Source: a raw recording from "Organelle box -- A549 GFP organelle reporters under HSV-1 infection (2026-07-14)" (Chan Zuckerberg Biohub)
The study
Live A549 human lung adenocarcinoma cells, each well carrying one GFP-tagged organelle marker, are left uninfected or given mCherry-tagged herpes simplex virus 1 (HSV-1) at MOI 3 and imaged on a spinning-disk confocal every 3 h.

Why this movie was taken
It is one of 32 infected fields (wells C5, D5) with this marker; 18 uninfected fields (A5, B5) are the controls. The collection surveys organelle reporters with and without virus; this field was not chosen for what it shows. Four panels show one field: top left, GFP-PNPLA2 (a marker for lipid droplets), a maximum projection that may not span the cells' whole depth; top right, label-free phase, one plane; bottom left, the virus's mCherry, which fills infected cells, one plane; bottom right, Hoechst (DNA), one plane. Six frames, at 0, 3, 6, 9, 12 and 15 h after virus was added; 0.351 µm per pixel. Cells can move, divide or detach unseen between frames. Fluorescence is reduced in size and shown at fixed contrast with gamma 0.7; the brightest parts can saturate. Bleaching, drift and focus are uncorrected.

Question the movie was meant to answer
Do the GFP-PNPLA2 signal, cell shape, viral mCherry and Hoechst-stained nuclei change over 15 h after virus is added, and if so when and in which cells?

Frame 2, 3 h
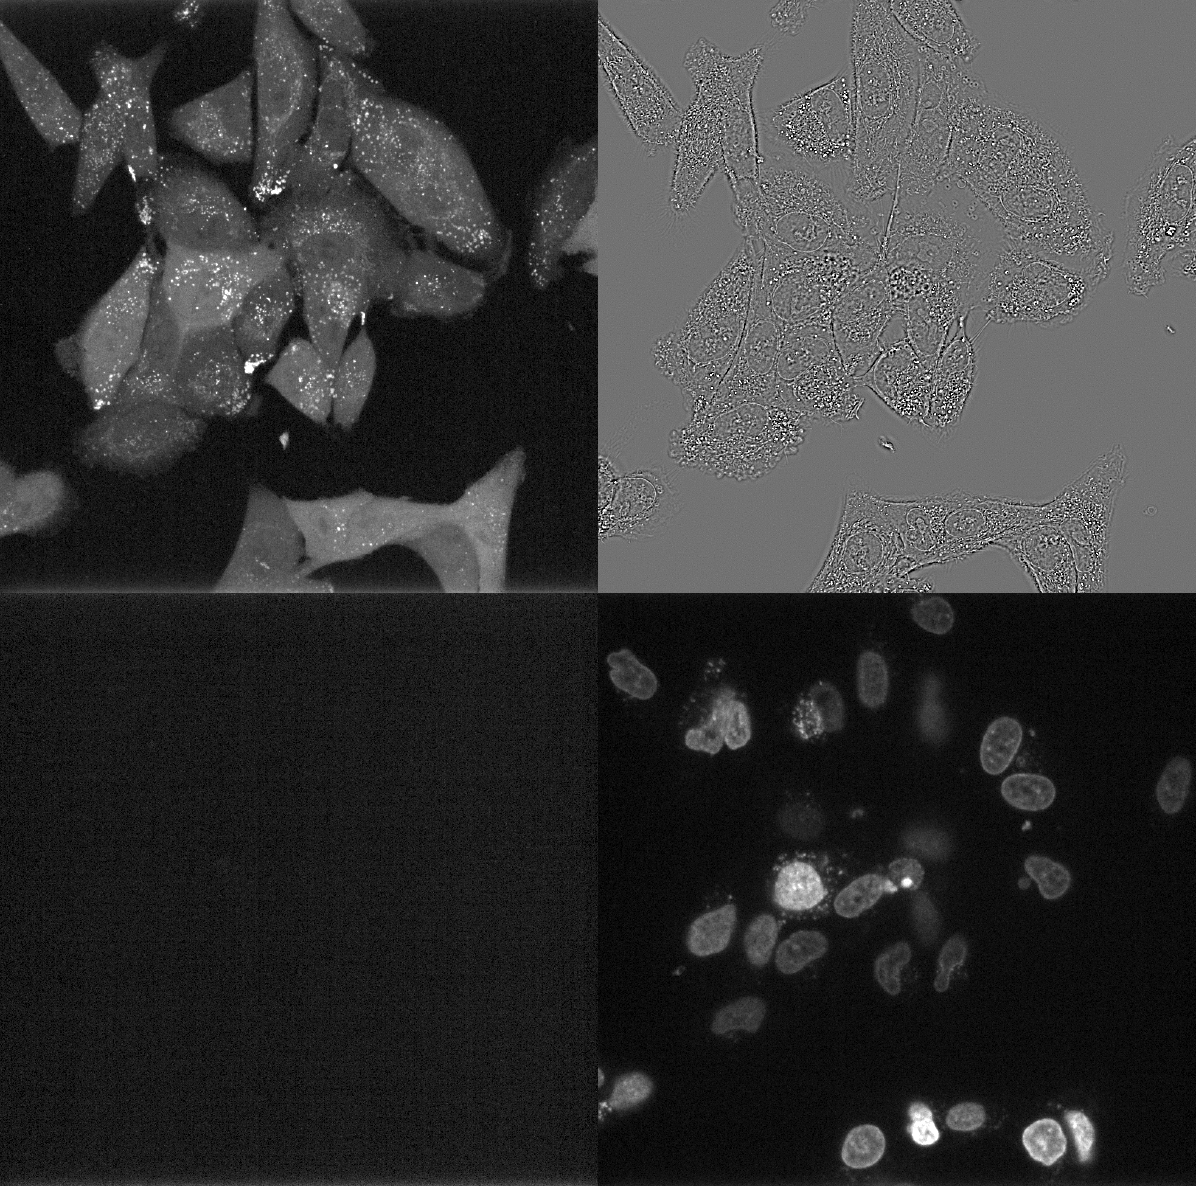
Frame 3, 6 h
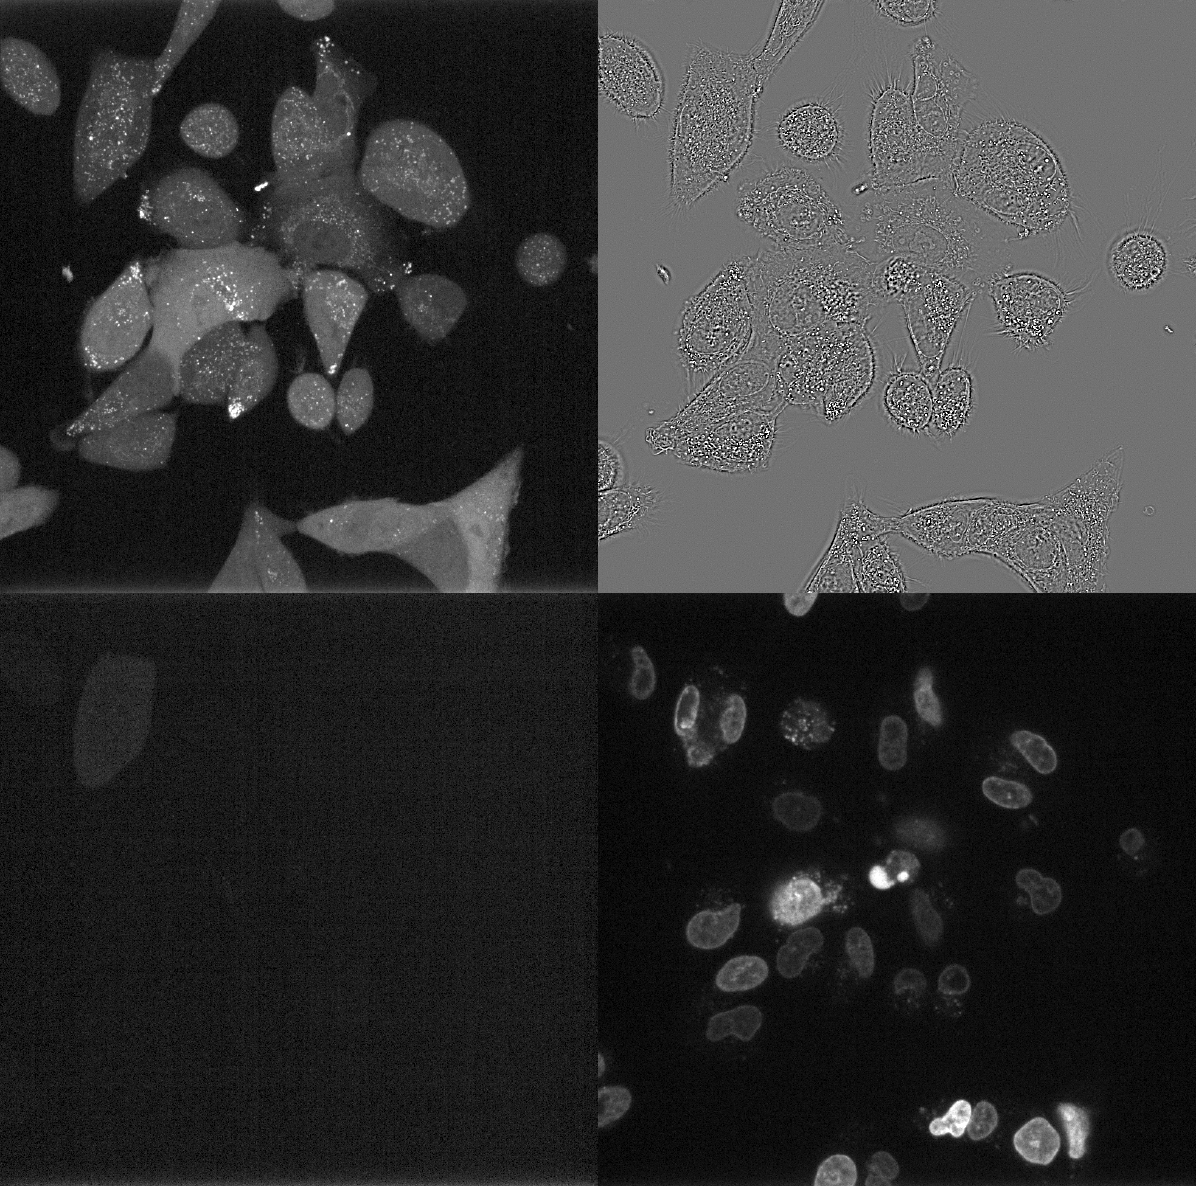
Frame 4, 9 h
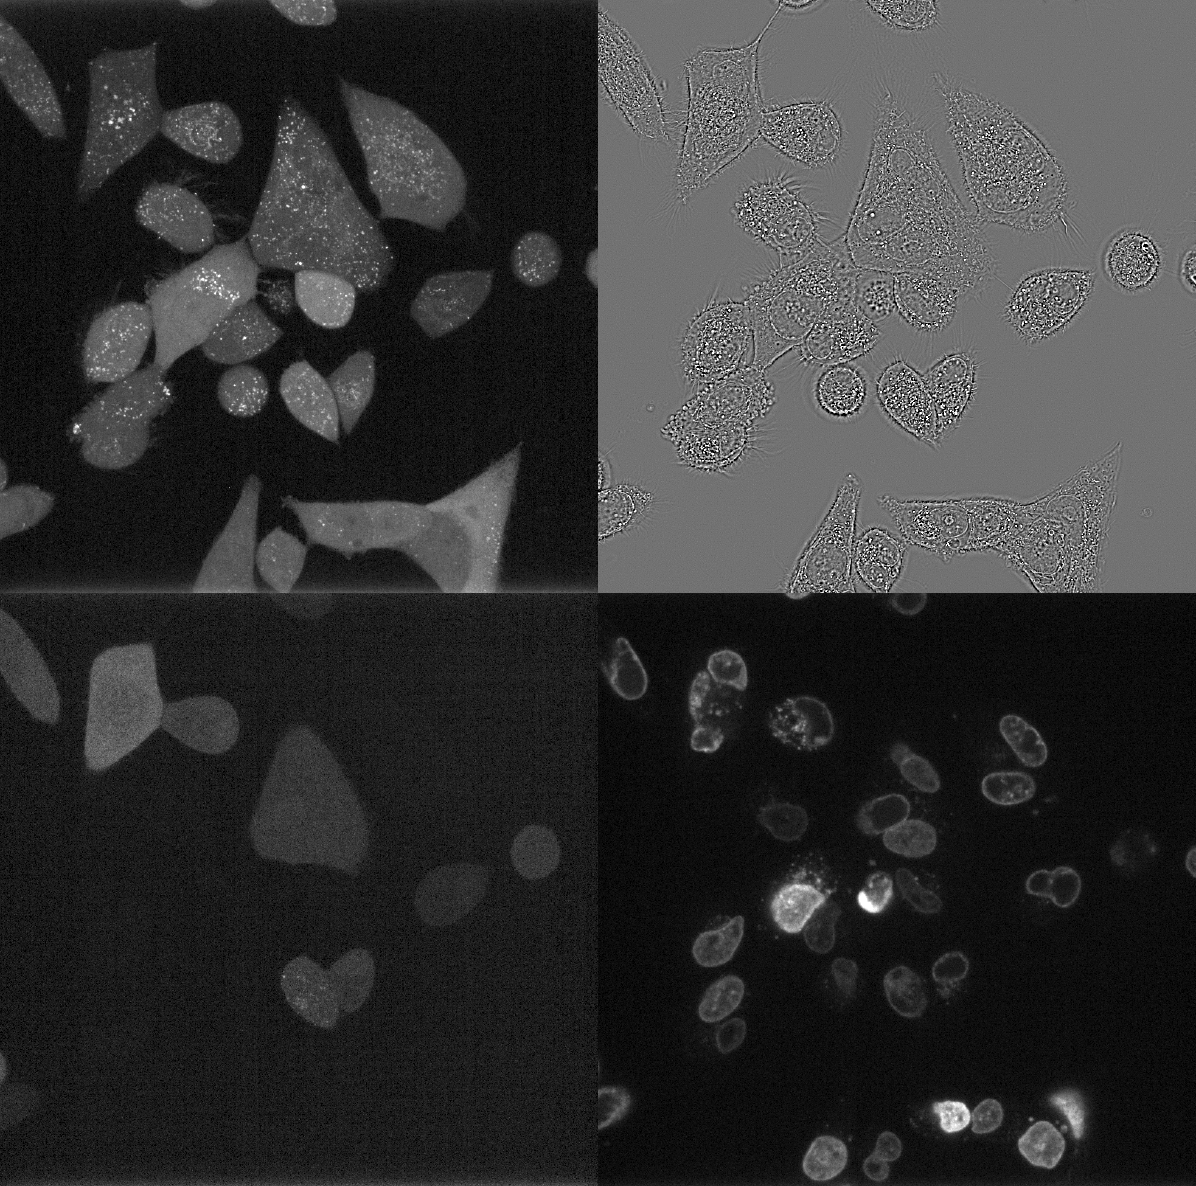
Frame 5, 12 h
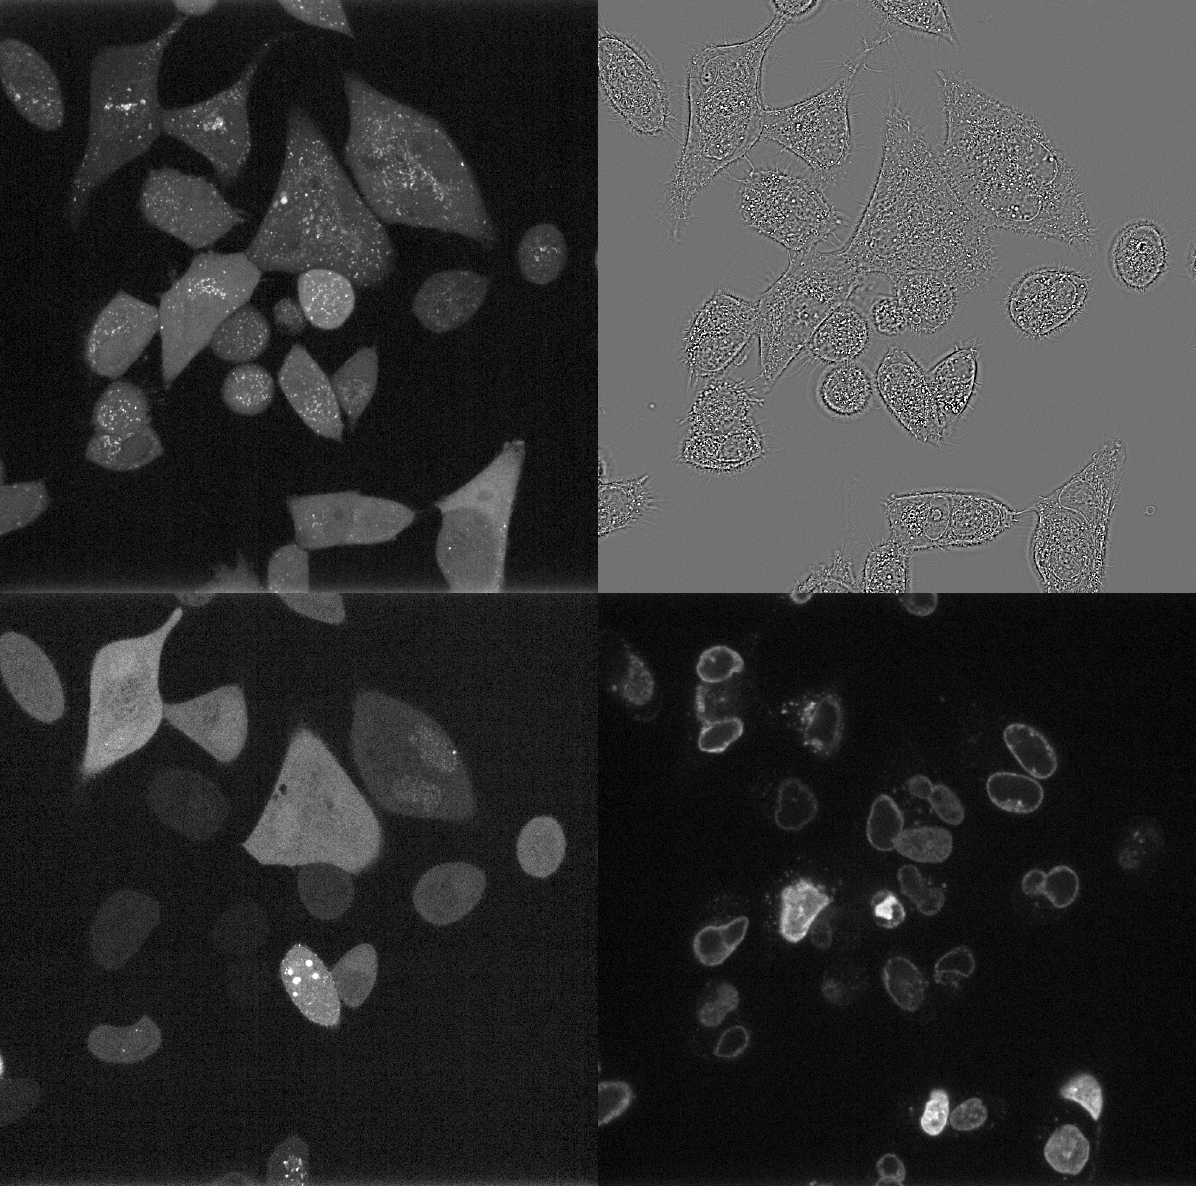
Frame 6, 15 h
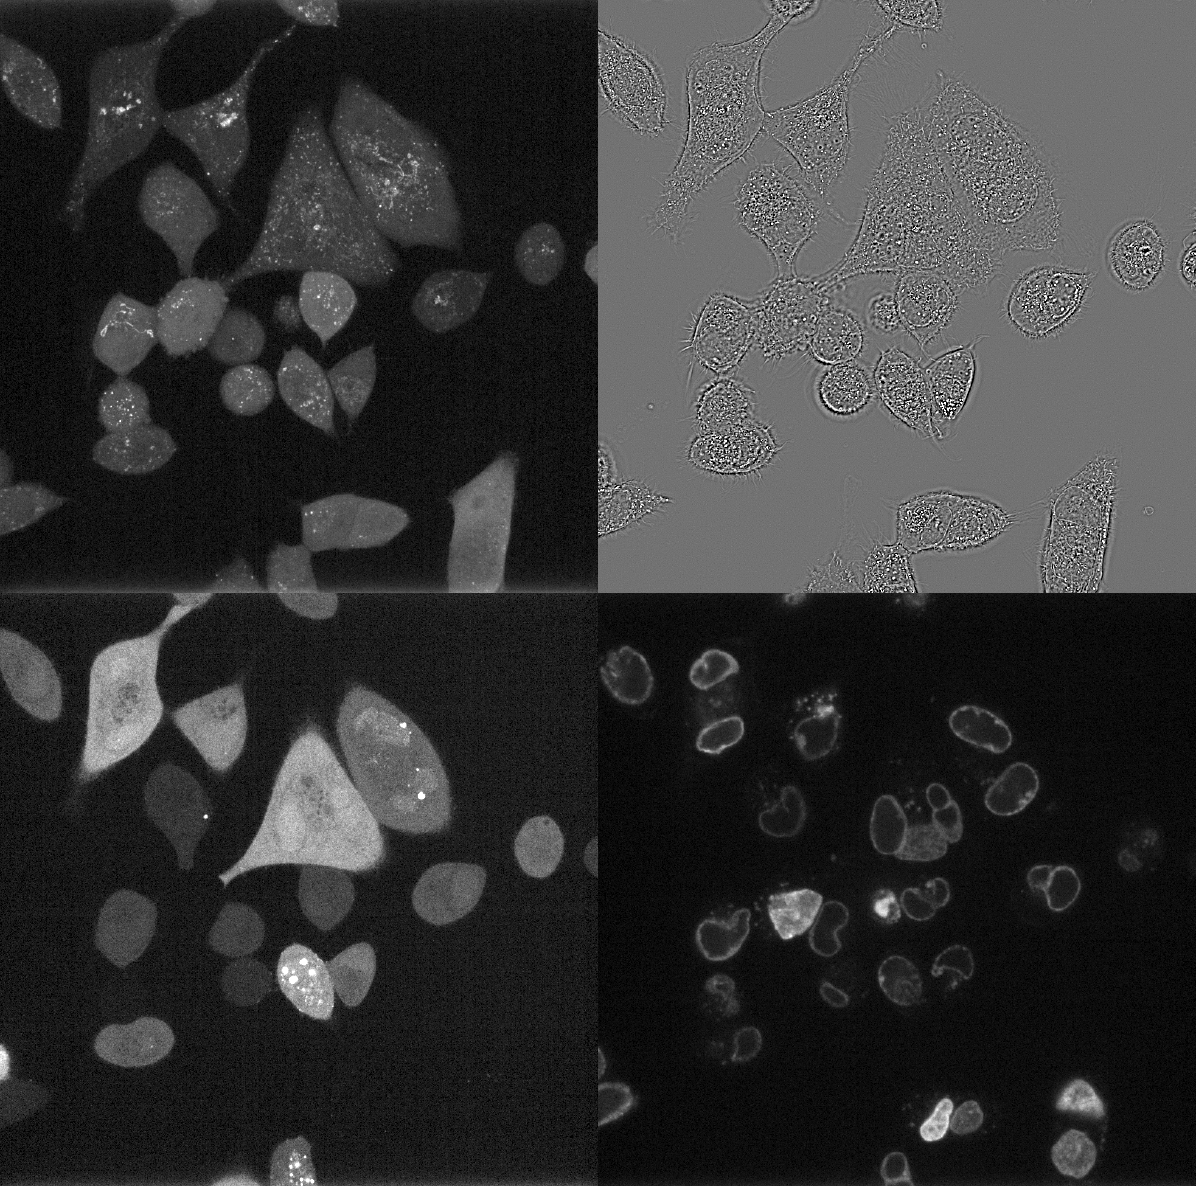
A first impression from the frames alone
Large bright mCherry globules form within the nuclear outline of one cell but not in its adjacent partner. Frames: the pair's left cell has small spots at 9 h and several large, very bright globules at 12-15 h. Its touching partner, also positive, keeps smooth signal. A bottom-edge cell also carries granules. A freely soluble reporter should not condense like this. Inference: aggregates, condensates, viral assemblies or chaperone-rich nuclear domains, with growth by fusion or coarsening possible. The contrast between two adjoining cells of similar size suggests a threshold or a difference in viral dose or genome rather than a general effect of expression level, since brighter cells lack the globules.

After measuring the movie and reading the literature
Viral red globules form inside some infected nuclei
In about a quarter of herpes-infected lung-cell nuclei (14 of 55 at 15 hours) the virus's red reporter gathers into bright spots over the nucleus while equally red neighbours stay smooth; this resembles nuclear aggregates already published for herpesviruses with a fluorescently tagged capsid protein, but what the spots are was not tested.

Not testable here: what the globules are made of. The record does not name the mCherry construct, and there are no stains, mCherry sections or FRAP. What follows separates what is seen from what is inferred.

Seen. In one of two touching infected cells, viral mCherry is in faint spots at 9 h and in five round globules of about 2-3 µm at 12 h, all five within the Hoechst outline; the partner, with its nucleus in the same plane, is smooth. The globules clip at the display ceiling, so contrast (at least 2.3-fold at 12 h) is a lower limit and growth or fusion cannot be judged. GFP is not raised there, which excludes bleed-through.

It is not a one-cell oddity. All four infected fields, from two wells, contain such nuclei: 14 of 55 mCherry-positive nuclei at 15 h, by a detector that undercounts. Two uninfected movies have essentially none, but they have no mCherry either. At 15 h, 68 of 77 spots lie over nuclei; 25 of 32 spot clusters exceed local chance, and a 1.4 µm channel shift does not change this. Six clusters lie wholly outside nuclei.

Could imaging make it? mCherry and Hoechst are single planes, not projections, so no layers were added together. A plane about a micrometre thick cannot fully exclude something pressed against the nucleus, and smooth cells may hide globules in other planes. Gamma and clipping affect size, not presence.

Brightness does not predict spots across 55 nuclei (266 vs 306, p = 0.51), agreeing with the reader. The focal pair is weaker evidence: its globule cell is twice as bright as its partner. Viral dose was not measured. Spot nuclei are also more granular elsewhere (p = 0.002), but mCherry is no more nuclear in them (p = 0.66), which does not help a nuclear-fusion reading. In one field some early spots are no longer distinct by 15 h.

Inferred. The reader's premise of a soluble reporter is unverified. The simplest explanation is that some mCherry is attached to a late nuclear viral protein: fluorescent VP26 is known to make large nuclear aggregates that vary with tag, cell type and time (PMC3432071). Against it, most positive cells are diffuse. Chaperone-rich nuclear domains that take up misfolded GFP (PMC2752995) are the main rival; lysosomes and a mixed stock are less likely.

What is left as new is a frequency and timing in A549 cells for a known kind of structure. It would matter more only if the virus expresses unfused mCherry; the construct is the first thing to check.

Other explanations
1. Virus-induced chaperone-enriched (VICE) domains or nuclear inclusions capturing overexpressed or misfolded reporter (about 20%). For: a misfolded GFP reporter enters VICE domains beside replication compartments (PMC2752995). Against: those form at 2-6 h, earlier than seen here. Needs chaperone staining, not available. Overlaps with the leading explanation.
2. Lysosomes or autophagosomes holding mCherry beside, above or below the nucleus (about 12%). For: mCherry can persist in lysosomes; 9 of 77 spots are outside the mask and others sit at the rim. Against: nuclear excess in 25 of 32 clusters, stable to a 1.4 µm shift. Needs sections or a lysosome dye, not available.
3. Mixed virus stock, some genomes with free and others with fused mCherry (about 10%, can coexist). For: two phenotypes at overlapping brightness. Against: nothing in the record; nuclear enrichment is similar in the two groups (p = 0.66).
4. Focus, saturation, bleed-through or autofluorescence (under 3%). Against: persistence, absence from GFP, absence in controls, smooth in-focus partner. Some smooth cells may hold globules outside the single plane.
5. Expression threshold alone: not supported across 55 nuclei (p = 0.51). In the focal pair the globule cell is twice as bright, so expression, dose or rate is not excluded there. Viral dose and genome number were not measured.

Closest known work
Nearest, PMC3432071 (opened by passages): HSV-1 with fluorescent VP26 forms large nuclear aggregates holding VP5 and VP26, depending on tag, cell type and stage; mRFP-VP26 only late. Same: nuclear, large, late, variable. Differs: known fusion, mostly fixed cells. Left as new: only the A549 time course and the frequency (14 of 55 nuclei) with no dependence on brightness, for an unnamed mCherry virus.
PMC2752995 (opened by passages): VICE domains take up misfolded GFP in HSV-1 nuclei. Differs: transfected reporter, earlier, chaperone-stained.
PMC3116869 (opened by passages): in PRV, VP26-mRFP concentrates in nuclei while soluble dTomato fills cells.
PMC7948757 (opened by passages): dual-reporter HSV-1 with strong cell-to-cell variation; no nuclear globules in the passages read.
PMC12716837 (opened by passages): eYFP-VP26 punctate; cites Ward 1996 on assemblons (not opened).
PMC8123221 (abstract only): ICP4 forms liquid-like nuclear condensates.
PMC3931630 (abstract only): mCherry tags in lysosomes.

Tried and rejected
Three detectors against a median background flagged cell edges; their counts are discarded, including 67 of 169 in nuclei against 55 expected. The replacement demands a dimmer but non-background ring around each spot; it still marks a few thin processes and misses merged blobs and frame-edge cells. The pooled 141 of 160 repeats globules across frames and used a dilated mask; it is replaced by the 15 h cluster test. Brightness threshold: not supported. Nuclear enrichment in spot nuclei: no difference. Persistence is not uniform: in D5_3 nuclei with spots go 4/11, 4/13, 3/16, and some 9 h spots are no longer distinct at 15 h, from plane change, masking by brighter background, or loss. Growth and fusion could not be tested. 'inj/20 0' before 15 h in a check means the test was not run.

